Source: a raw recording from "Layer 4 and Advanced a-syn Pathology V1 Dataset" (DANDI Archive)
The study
Alpha-synuclein preformed fibrils, which seed Lewy-like aggregates, were injected into mouse primary visual cortex (V1), and neuronal calcium was imaged there in vivo, in layer 4 at 3-6 months and in another mouse line at an advanced stage of pathology.

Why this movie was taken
It is one of many runs collected to follow V1 activity; nobody chose it for what it shows. Live Scnn1a-Cre:GCaMP8s mouse 1085, 6 months after injection; whether it got fibrils or was a control is not stated. GCaMP8s, mainly in layer 4 excitatory neurons, brightens when they fire; it does not label aggregates. Two-photon imaging at 10 Hz. Left: fluorescence. Right: dF/F, the rise above each pixel's 30th percentile in this clip, black 0% to white +52%; fine speckle is noise, embossed edges are tissue motion. The run is labelled DG, read as drifting gratings; stimulus times are not stored. The 59.6 s clip has 150 frames, each averaging 4 raw frames (0.4 s), from raw frames 282-881 of 1500, so brief events are blurred. Frames were rigidly aligned, smoothed and downsized; bleaching was not corrected. Scale is not recorded; the view may be rotated or mirrored.

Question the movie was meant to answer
Which labelled V1 cells, if any, change in calcium during a visual stimulation run, when, and how are any changes distributed across cells and time?

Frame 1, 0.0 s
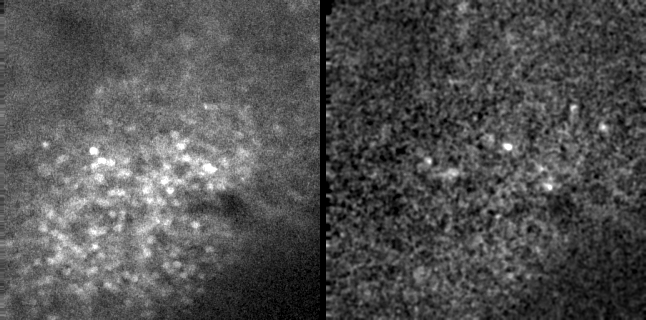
Layer 4 excitatory neurons of mouse V1 fill the densely labelled patch, where many closely packed cell bodies sit in a haze of fluorescence probably coming from neurites and out-of-focus cells. From other work, these cells receive visual drive from the thalamus (the dLGN), share it through recurrent excitation under inhibitory control, and relay it largely to layer 2/3. Spikes open voltage-gated calcium channels, and GCaMP8s brightens as calcium enters, then dims as it is pumped out and buffered. Drifting gratings should recruit cells whose receptive field and orientation preference match. The run asks who responds and when, in cortex that may or may not carry seeded alpha-synuclein.

At this moment activity is sparse: about half a dozen compact, soma-sized spots stand clearly above their own baseline, scattered among many labelled neighbours that do not. One of the brighter cells in the upper part of the patch is strongly elevated, whereas the brightest cell of all is not, so resting brightness probably reflects indicator expression or steady calcium rather than current firing. The dark gap beside the patch is probably a vessel or its shadow. With no stimulus times, these cells could be visually driven or spontaneously active.

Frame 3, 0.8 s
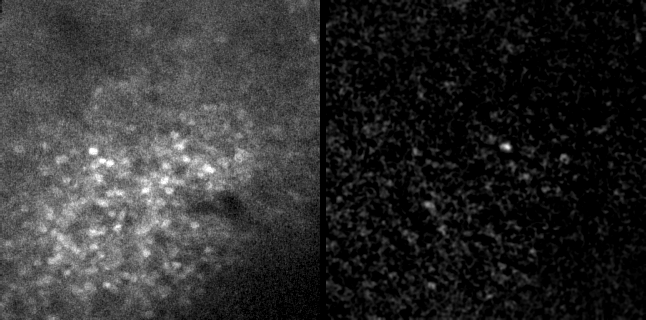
Most of the cells active at the start are losing calcium, while one neuron in the upper part of the patch stays strongly elevated, only slightly weaker after 0.8 s. The active cell beside the vessel-like gap and the one at the far edge of the patch are still raised at 0.4 s but have sunk into the noise by 0.8 s, as expected when spiking stops and pumps and buffers clear calcium. The persistent cell probably kept firing or is decaying from a larger burst. Another soma becomes weakly raised as a ring, consistent with GCaMP in cytoplasm around an unlabelled nucleus, and two lower-patch cells are raised briefly at 0.4 s. Activity is therefore being reshuffled cell by cell, not simply fading in unison.

The diffuse signal also collapses, by 11-15% in the dense patch, in sparse tissue and over the vessel-like gap alike. So even a fall suggests haze shared across the field, probably from neurites and out-of-focus cells, with stray light possible. Because that haze lies over every soma, part of the apparent loss in the weaker cells is not their own.

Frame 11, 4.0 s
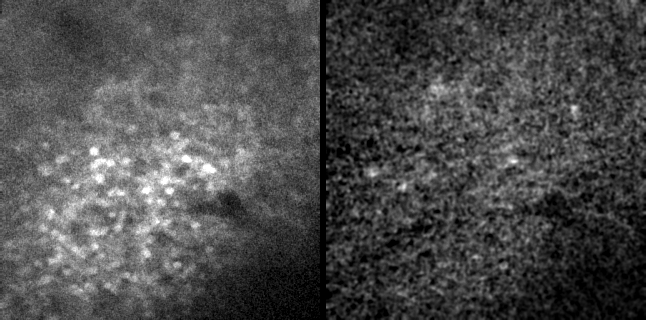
Layer 4 passes through a quiet spell and then a different set of cells becomes active. The persistent neuron keeps losing calcium, weaker at 1.2 s and barely detectable by 2.0 s, so it was probably clearing calcium after a burst rather than firing on. The ring-like soma strengthens at 1.2 s, supporting a real, brief response, then drops into the noise by 2.0 s. At 2.4 s almost no cell stands out.

At 2.8 s, a compact source at the sparse upper edge of the patch rises, then spreads into a dimmer glow, perhaps a soma with nearby neurites. By 4.0 s a few scattered cells are raised, including one close to the now-quiet persistent neuron and one at the upper far side that was already rising at 3.6 s.

The diffuse signal also climbs, by nearly a fifth in the dense patch and sparse tissue, and by a smaller absolute amount over the vessel-like gap and in the dark corner. A rise that scales roughly with how bright the tissue already is fits neuropil and out-of-focus cells brightening together. Synchronous drive is plausible, though stray light or slight movement, which leaves faint streaks at 4.0 s, may add to it.

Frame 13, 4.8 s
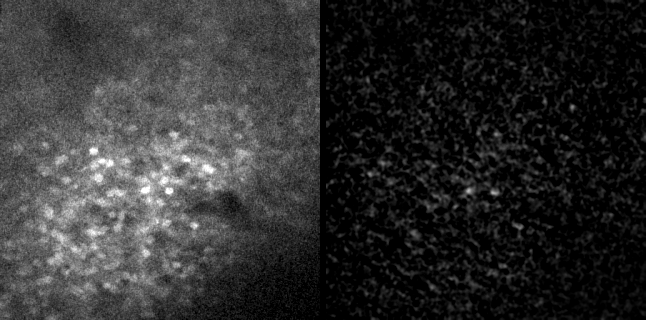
Two neighbouring layer 4 neurons near the vessel-like gap gain calcium together, absent at 4.0 s and clearly raised by 4.4 s. Both are compact, soma-sized and separated by tissue that stays low, so these are probably two cells firing rather than one patch of glowing neuropil. They may share thalamic input or recurrent excitation, but one pairing could be chance, and 0.4 s averaging hides which fired first. By 4.8 s both are weaker yet still stand out, having lost roughly a quarter of their excess over the surrounding tissue, consistent with calcium clearing after a short burst.

Most cells raised at 4.0 s have meanwhile lost their signal, including the one near the formerly persistent neuron; the cell at the upper far side keeps only a faint trace. The glow at the sparse edge also vanishes.

The diffuse signal falls 10-13% in both the dense patch and the sparse tissue, probably as neuropil and out-of-focus cells dim together. The pair's decline outlasts this correction, so it is probably their own calcium.

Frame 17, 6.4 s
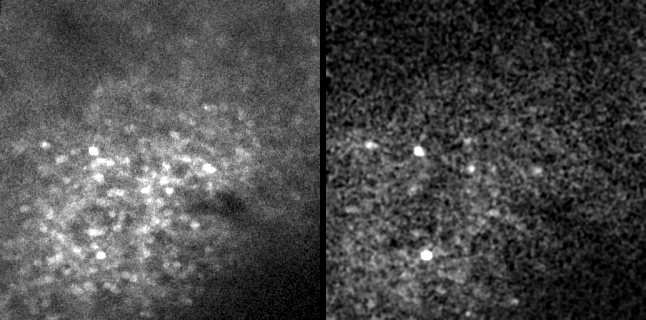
Layer 4 goes quiet, then a small, scattered group of neurons fires almost together. The pair near the vessel-like gap sinks into the noise by 5.2 s, and no cell stands out strongly through 5.6 s. At 6.0 s two well-separated somata begin to rise, and by 6.4 s both reach the display ceiling (at least +52%). GCaMP8s rises within milliseconds of a spike in mouse V1 (PMC10060165), so this growth probably reflects continued spiking, or a burst that began late in the 6.0 s average. At 6.4 s a cell at the patch's far edge joins almost as strongly, with two weaker cells.

One strong responder is the brightest neuron of the patch, but the lower one barely stood out at 4.8 s, so resting brightness did not predict firing. Most neighbours stay low, so a focus shift alone is an unlikely explanation for these compact rises.

The diffuse signal climbs alongside them, first over the dense lower patch, which fits rising neuropil activity. Shared thalamic or recurrent drive is plausible, but a grating onset cannot be confirmed.

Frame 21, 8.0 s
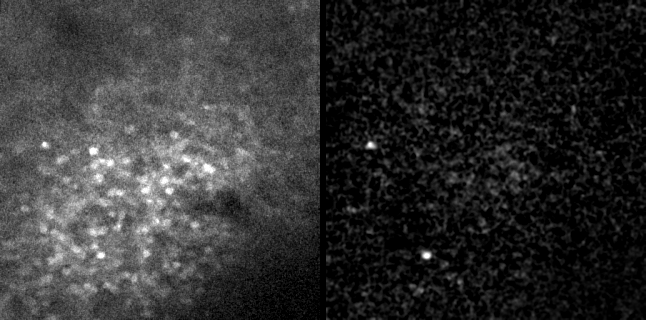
The layer 4 neurons that fired together now follow separate time courses. The brightest neuron stays close to the display ceiling through 7.2 s, weakens by 7.6 s and is lost by 8.0 s, as expected if its burst ended and pumps cleared the calcium. The lower one stays at the ceiling through 7.6 s and is still strong at 8.0 s, so it probably kept spiking or started from a much higher peak that the ceiling hides. The cell at the patch's far edge strengthens until about 7.6 s, which fits later or continued firing. The weaker joiners fade. Shared drive may have started this group, but each cell's own input or adaptation then seems to set its duration.

The upper far-side cell, active at 4.0 s, is raised again at 7.6 s and faintly at 8.0 s. One soma-sized spot in the lower patch stays below baseline relative to its surroundings at 7.2-7.6 s, possibly a usually active cell pausing.

At 8.0 s the diffuse signal collapses even in sparse tissue while two somata remain near their peak, so their responses do not depend on it.

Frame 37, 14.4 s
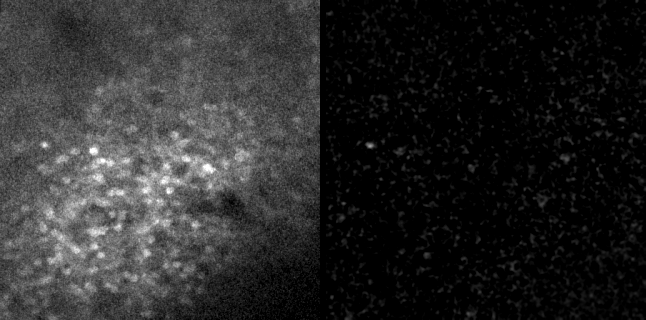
The far-edge neuron outlasts the rest of its group, staying near the display ceiling through 11.2 s before weakening by 12.4 s. GCaMP8s signals normally fall within about a second once spiking stops, so this cell probably fired repeatedly, whether driven by a grating, by recurrent input or spontaneously. The lower responder dims stepwise from about 8.4 to 10.0 s, consistent with tapering spiking and calcium clearance.

A soma beside the brightest neuron fires at 10.4-10.8 s, and by 11.2 s a cell just below the lower responder and a cluster along the patch's lower border are also raised. The upper far-side cell returns at 11.6-12.0 s, its third rise after 4.0 and 7.6 s, so it is recurring about every four seconds, as repeated stimuli could cause. Another upper-patch soma is raised for a single interval at 12.8 s, probably a brief burst.

Diffuse signal is high at 10-12 s, most clearly over the dense patch, and nearly gone by 13.2 s, probably reflecting wider neuropil activity. Only the far-edge cell remains faintly raised at 14.4 s.

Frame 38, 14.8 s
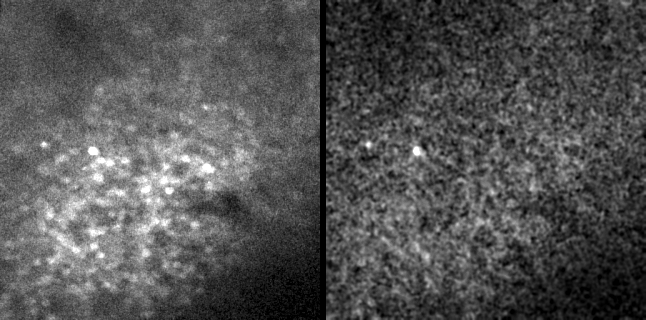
The brightest layer 4 neuron, in the upper part of the patch, fires abruptly, ending the lull. Its soma was not raised above its own baseline at 14.4 s, but reaches the display ceiling by 14.8 s, so a spike burst probably drove rapid calcium entry within this one interval. The rise is compact and far exceeds its surroundings, and its equally well-labelled neighbours do not match it.

The far-edge neuron also remains raised. It and the lower responder both look stronger, but most of that gain is shared with the background, so their renewed firing is uncertain.

The diffuse signal jumps by about a fifth in the dense patch, the sparse tissue and over the vessel-like gap alike. Synchronous neuropil drive, as at a grating onset, could do this; in other V1 work neuropil responds to moving gratings more reliably than neighbouring cell bodies (PMC5519560). The arrangement of cells changes no more than usual, which makes a return of focus less likely, though stray light could contribute. Few somata stand out above the haze, so the drive may be broad but weak in most cells.

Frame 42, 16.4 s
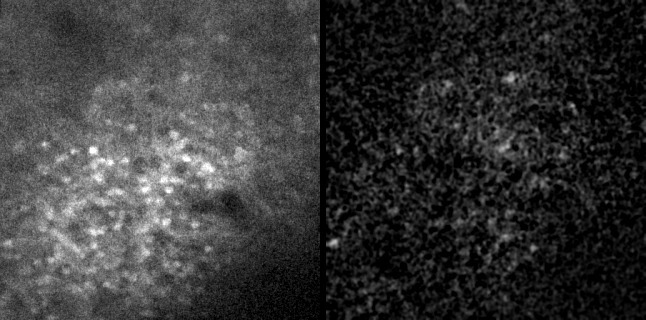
The brightest layer 4 neuron ends its burst while activity passes briefly to others. It stays at the display ceiling at 15.2 s, is still strong at 15.6 s and has sunk near the noise by 16.0 s, so firing probably stopped and calcium cleared within a few hundred milliseconds. A small cell beside it and another nearer the vessel-like gap rise only at 15.2 s, consistent with brief firing, while the far-edge neuron fades.

From 15.6 s, a source at the sparse upper edge and a cell at the lower far margin of the view rise and persist, both peaking at 16.0 s and still raised at 16.4 s while the diffuse signal falls. That favours active cells over a background effect. The upper far-side cell is also raised at 16.4 s, again about four seconds after its last appearance. The image is slightly softer at 15.6-16.0 s, so brief movement is possible, but the arrangement of cells is otherwise stable. The field-wide drop at 16.4 s more probably ends a shared neuropil rise.

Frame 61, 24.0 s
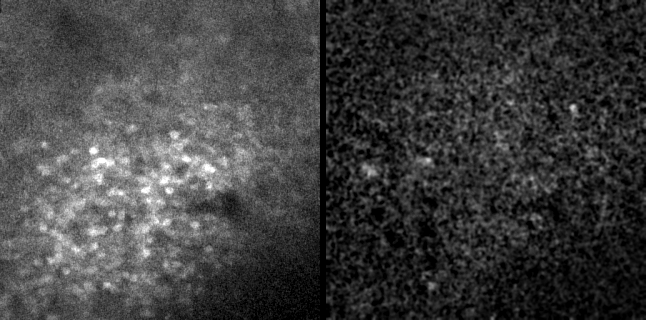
Layer 4 activity stays sparse, but the same sites come back. The sources at the upper edge and lower margin are lost by 17.6 s, and little stands out through 18.8 s. At 19.6 s the upper-patch neuron that was active at the very start fires again; it stays raised through 20.8 s, even as the diffuse signal falls away, and fades by 21.6 s. This is probably a burst lasting over a second.

From 22.4 to 23.6 s one soma beside the brightest neuron is strongly raised, almost at the display ceiling at 23.2 s, while its neighbours stay low. It, or a cell touching it, is weakly raised at 20.0 s and again at 24.0 s.

The upper far-side cell returns at 20.0 and 24.0 s, and a cell at the patch's outer margin accompanies it, as it did at 4.0 and 11.6-12.0 s. The far-side cell has now risen at about 4, 8, 12, 16, 20 and 24 s, and the diffuse signal has crested near most of these times. Such regularity is hard to get from spontaneous activity and probably reflects repeated gratings, although no stimulus times confirm it.

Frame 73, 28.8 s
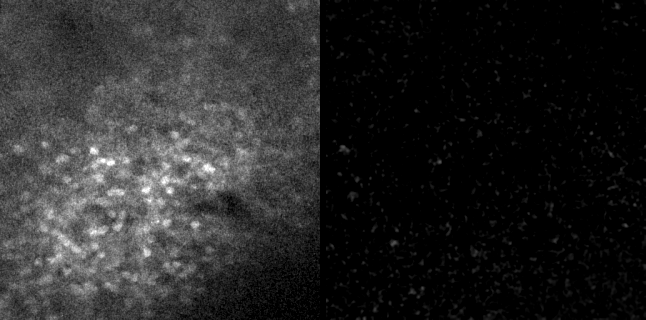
Layer 4 stays mostly quiet, with weak, scattered calcium rises and no strong burst. The cells raised at 24.0 s sink into the noise by 24.8 s. A site in the lower patch rises at 26.0 s and again at 26.8-27.2 s, joined by a second soma-sized spot nearby, and both fade by 28.0 s, which fits brief, modest firing. The diffuse rise at 27.2 s favours the lower field, so local neuropil activity is plausible, although uneven tissue movement could also do this.

The soma beside the brightest neuron fires again at 26.8 s, standing out clearly against a dark background, and a neighbour is weakly raised at 28.0-28.4 s.

The upper far-side cell returns at 28.0 s when the surrounding signal is almost absent, so its rise is its own. It has now appeared on every four-second cycle, which strengthens the case for a repeating stimulus. At 28.8 s the diffuse signal is at its lowest, in the trough that follows each crest, and hardly any cell stands out.

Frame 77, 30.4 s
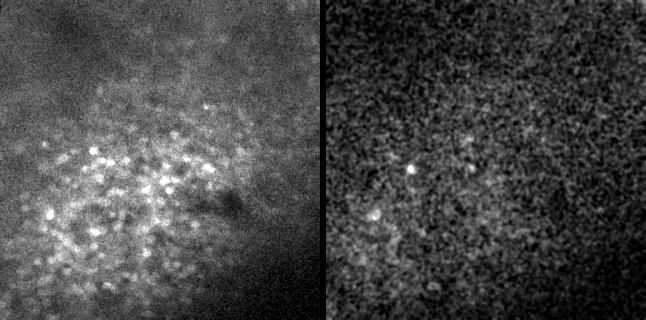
Layer 4 stays nearly silent until 30.0 s, then two neurons become strongly elevated together at 30.4 s. Only isolated weak rises interrupt the lull: a far-edge cell at 29.2 s has faded by 29.6 s, and a cell in the upper middle of the patch appears at 30.0 s and remains at 30.4 s, making brief firing there more credible. The strongest responder, a small soma just below the brightest neuron, goes from near baseline to about the display ceiling within one interval, as a burst would. The second, toward the patch's lower far edge, has a slightly dim centre, consistent with cytoplasmic GCaMP around a nucleus.

The diffuse signal jumps too, by about 17% in the dense patch and 9% in sparse tissue. The patch's larger share and the somata firing with it favour neural drive over stray light. A compact cell at the sparse upper edge also rises above its surroundings. The arrangement of cells is otherwise no more altered than usual, so a depth shift is not needed to explain this shared onset.

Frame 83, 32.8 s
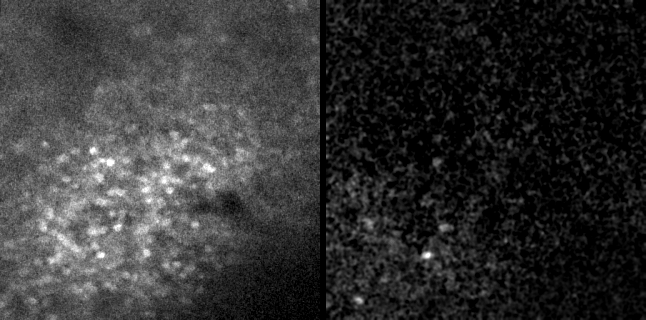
Layer 4 activity shifts from the pair raised at 30.4 s to neurons lower in the patch, at least one of which appears to fire twice. The lower far-edge cell of that pair fades over about a second and a half, whereas the small soma below the brightest neuron drops sharply, then stays raised until 32.4 s. That tail could be sparse continued spiking, and it makes a momentary focus artefact unlikely.

The lower responder that fired at 6.4 s becomes active again: it rises steeply at 31.2 s, is weak by 32.0 s, then rises strongly at 32.4 s and stays high at 32.8 s. A cell at the lower margin follows a similar course, but its second rise is clearest only at 32.8 s. Two bursts about 1.2 s apart could reflect passing grating bars or separate stimuli, but cannot establish a rhythm.

A neighbour joins at 32.4 s and weakens. The upper far-side cell is raised at 31.6-32.4 s, keeping its four-second schedule. The diffuse signal collapses at 32.8 s, yet the two repeating cells persist, favouring real calcium rises.

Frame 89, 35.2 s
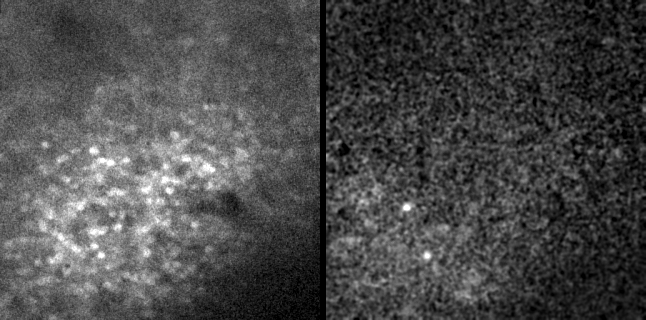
One lower-patch neuron carries most of the visible layer 4 response, and a second joins it only at the end. The lower responder keeps a strong calcium signal at 33.2 s even as the diffuse signal falls further, so its second response is not a background effect. It then dims and holds a moderate plateau from 34.0 to 35.2 s, probably from reduced but continuing spiking. Its apparent brightening at 35.2 s nearly disappears when the surrounding rise is taken away, so a third burst is not supported. The lower-margin cell that shared its earlier peaks has faded by 33.6 s and does not clearly return, which argues against tightly shared drive.

A neuron higher in the patch, weakly raised from about 33.6 s and stronger at 34.8 s, jumps to about the display ceiling at 35.2 s, as a burst would. A spot in the sparse tissue is raised briefly at 34.8 s.

The diffuse signal rises almost everywhere at 35.2 s, again on the four-second cycle, which fits stimulus-driven neuropil, with stray light a possible smaller part.

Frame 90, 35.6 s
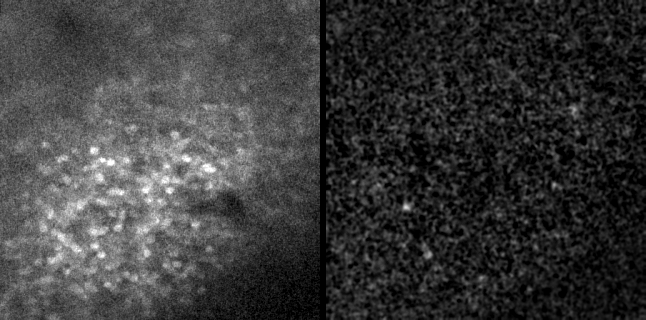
Both active layer 4 neurons dim within one interval, but much of the fall is shared with the tissue around them. Above its surroundings, the higher cell loses only about a sixth of its signal and the lower soma about a third. The higher cell's display ceiling at 35.2 s may hide a larger peak, so the two decays cannot be compared. Both are therefore still above baseline, probably clearing calcium or spiking at a lower rate, and their responses do not depend on the background surge.

The diffuse signal falls in dense and sparse tissue alike, as after earlier crests, while the arrangement of cell bodies barely changes. A declining shared neuropil signal is therefore more likely than a depth shift.

The faint spot at the upper far side is the recurring cell, appearing on time for its four-second schedule, so it is probably a real response. The spot beside the vessel-like gap is too weak to call, and no other fresh group is recruited.

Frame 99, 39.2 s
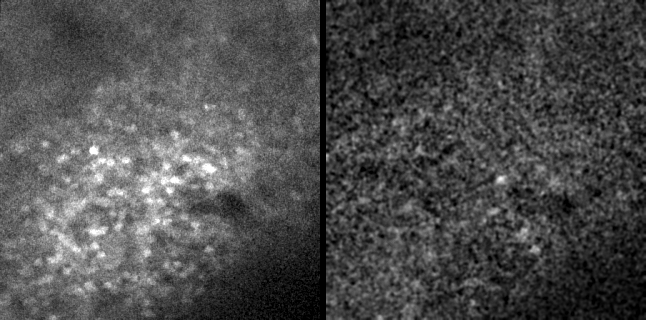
Layer 4 firing passes from one small group of neurons to another. The higher of the two previously active cells is weaker at 36.0 s, consistent with calcium clearance. From 36.4 s the brightest upper-patch neuron is raised, most clearly at 36.8 s when the diffuse signal is very low, so background cannot explain its rise; it then fades through 37.2-38.0 s.

At 37.2-37.6 s two touching lower-patch somata rise together, and the higher cell, or a neighbour overlapping it, is raised again amid a local glow, perhaps active neurites. One soma of the touching pair outlasts the other and is weak by 38.4 s. A cell in the middle of the patch, toward the vessel-like gap, rises at 38.0 s, weakens, and stands out again at 39.2 s, possibly a second burst.

Two weaker spots below the gap also appear at 39.2 s as the diffuse signal surges across sparse tissue too, four seconds after its crest at 35.2 s. The timing favours stimulus-locked drive of a wide neuropil population, while these named cells fire at their own times within the cycle. Spots that rise only with the surge remain insecure.

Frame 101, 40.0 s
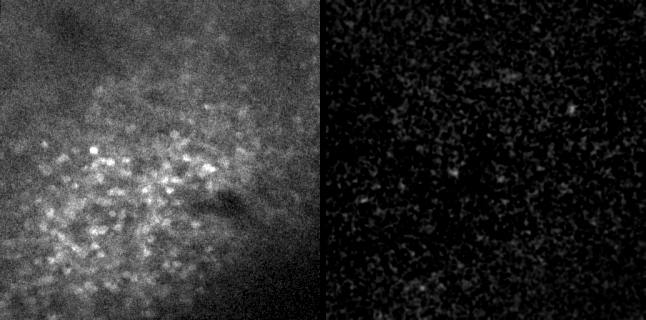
Layer 4 returns to near silence in two steps, and only a few weakly active cells remain. The mid-patch neuron near the vessel-like gap loses roughly a third of its excess signal by 39.6 s and is a faint residue at 40.0 s, consistent with a short burst ending and calcium being cleared. The two spots below the gap are already gone by 39.6 s, so they reflect at most brief firing.

A lower-margin site rises at 39.6 s but fades by 40.0 s. The upper far-side cell is raised at 39.6 s and stands out at 40.0 s despite the very low background, which favours real calcium entry. It has now risen on every four-second cycle of the movie, so a repeating stimulus is its most likely driver, though no stimulus log confirms this. A soma in the middle of the patch is weakly raised at 39.6 and 40.0 s.

The diffuse signal falls 9-12% in dense and sparse tissue and over the vessel-like gap, without a change in which cells are visible, probably as shared neuropil activity ends.

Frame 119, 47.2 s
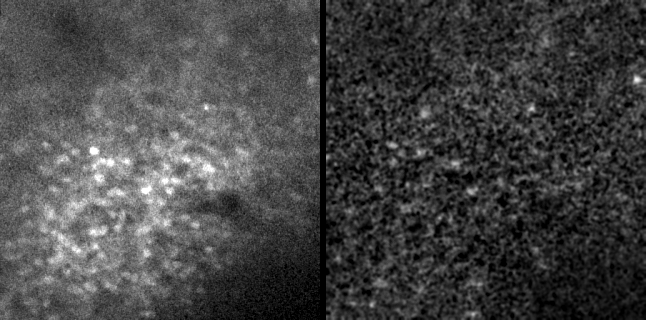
The brightest layer 4 neuron, in the upper part of the patch, is active longer than in its earlier responses, in two bouts. Its soma is at baseline at 41.2 s, strongly raised from 42.0 s and near the display ceiling at 42.8 s. It partly recovers after a dip at 43.6 s, sinks to a weak signal at 45.2 s, then rises again at 46.0-46.8 s and weakens by 47.2 s. Diffuse signal is very low at 42.4 s and through much of this time, so background cannot explain it. GCaMP8s clears faster than this, so the cell probably fired repeated bursts, about four seconds apart, perhaps to successive stimuli.

Other cells join separately. A local glow below the vessel-like gap is raised from 41.2 to 42.0 s and largely fades by 42.4 s. A mid-patch neuron near the gap peaks at 44.8 s and weakens by 46.0 s. A cell at the far margin of the view is weakly raised from about 43 s and strongly from 46.0 s, joined by a compact upper-edge cell. The upper far-side cell returns at 43.6-44.0 s, again on schedule.

The 47.2 s field-wide rise continues the same cycle, and several weak spots accompany it.

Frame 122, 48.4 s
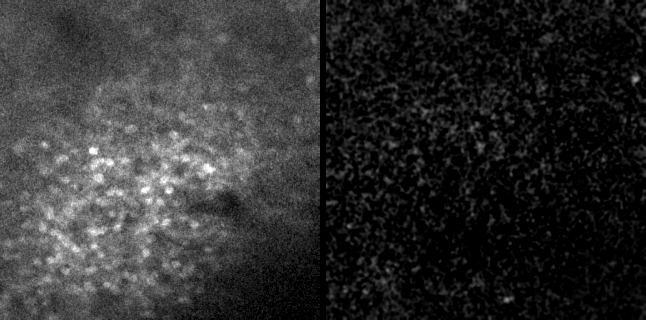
Layer 4 sinks back toward silence, and only the neuron at the far margin of the view keeps a clear calcium signal throughout. It was already strongly raised at 46.0 s and, though weaker, still stands out at 48.4 s against a very low background. It probably kept spiking at a falling rate, although slow tissue movement at this margin could contribute.

The weak group seen at 47.2 s breaks up. Most of its spots are lost by 47.6 s, while a soma in the patch's upper far part stays raised through 48.0 s and is faint at 48.4 s, suggesting firing over about a second. The upper-edge cell and the brightest neuron's soma fade into the recovering background by 48.0 s. The upper-edge cell has been raised since about 46.0 s, in dim and bright frames alike, so its signal is probably its own calcium rather than a product of the field-wide rise.

At 48.4 s the diffuse signal collapses, in the trough that follows each crest of the cycle. One small lower-margin site rises despite this, perhaps brief firing, but a single interval cannot establish it.

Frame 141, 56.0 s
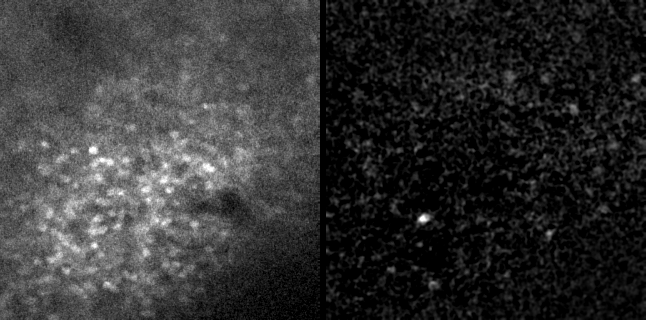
Layer 4 leaves near-silence through a few neurons firing at different times, ending with one strong, lasting response. Almost nothing stands out at 49.6 s. At 50.4 s a lower-patch soma begins to rise; it reaches the display ceiling at 51.2-51.6 s, is already falling at 52.0 s, then leaves a weak residue through 56.0 s, consistent with reduced spiking and calcium clearance. The far-edge neuron, strongly active near the start, fires again more weakly at 50.4-52.0 s.

At 53.2-53.6 s a soma beside the brightest neuron is clearly raised against a very low background, favouring real calcium entry. Both it and the brightest neuron are raised at 54.0-55.6 s and lost by 56.0 s. Meanwhile, a mid-to-lower patch soma goes from near baseline at 53.6 s to the display ceiling at 54.0 s and remains strong at 56.0 s. Its neighbours stay low, so it probably fired repeatedly, though the cause is unknown.

The upper far-side cell is weak or absent near 48 and 52 s but returns at 55.6-56.0 s. The far-margin cell fluctuates above its early level throughout, which suggests renewed firing, with tissue movement possible.

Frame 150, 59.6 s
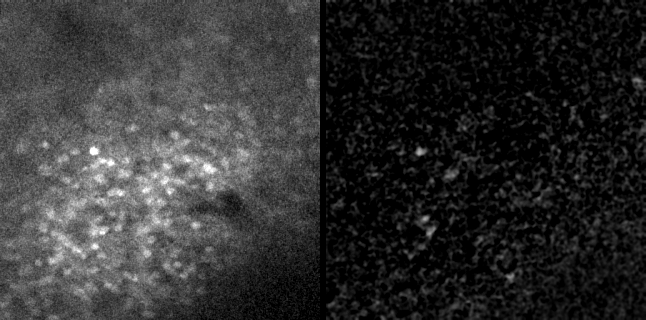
One layer 4 neuron in the mid-to-lower patch responds for about four and a half seconds in two surges, then declines. At the display ceiling at 54.0-55.6 s, it sags by about a quarter at 56.4 s and is back at the ceiling by 57.2-58.4 s. The recovery begins when the diffuse signal has almost disappeared, so background cannot explain it, and renewed spiking is likely. The gap of about four seconds between surges fits successive stimuli but could be chance. The signal falls from 58.8 s yet still stands clearly out at 59.2 and 59.6 s, as calcium is cleared. A touching neighbour is raised at 59.2-59.6 s, perhaps from brief firing or slight tissue movement.

The brightest neuron rises from 57.6 s and peaks at 58.8-59.2 s although the diffuse signal has fallen, favouring a real burst; it weakens by 59.6 s. The far-margin cell is also raised again from 58.0 s.

The clip ends with a few strong cells firing at separate times while most show no large rise of their own. Beneath them, the field and the upper far-side cell have kept a four-second rhythm that probably marks repeated gratings. Nothing here reveals alpha-synuclein's influence.

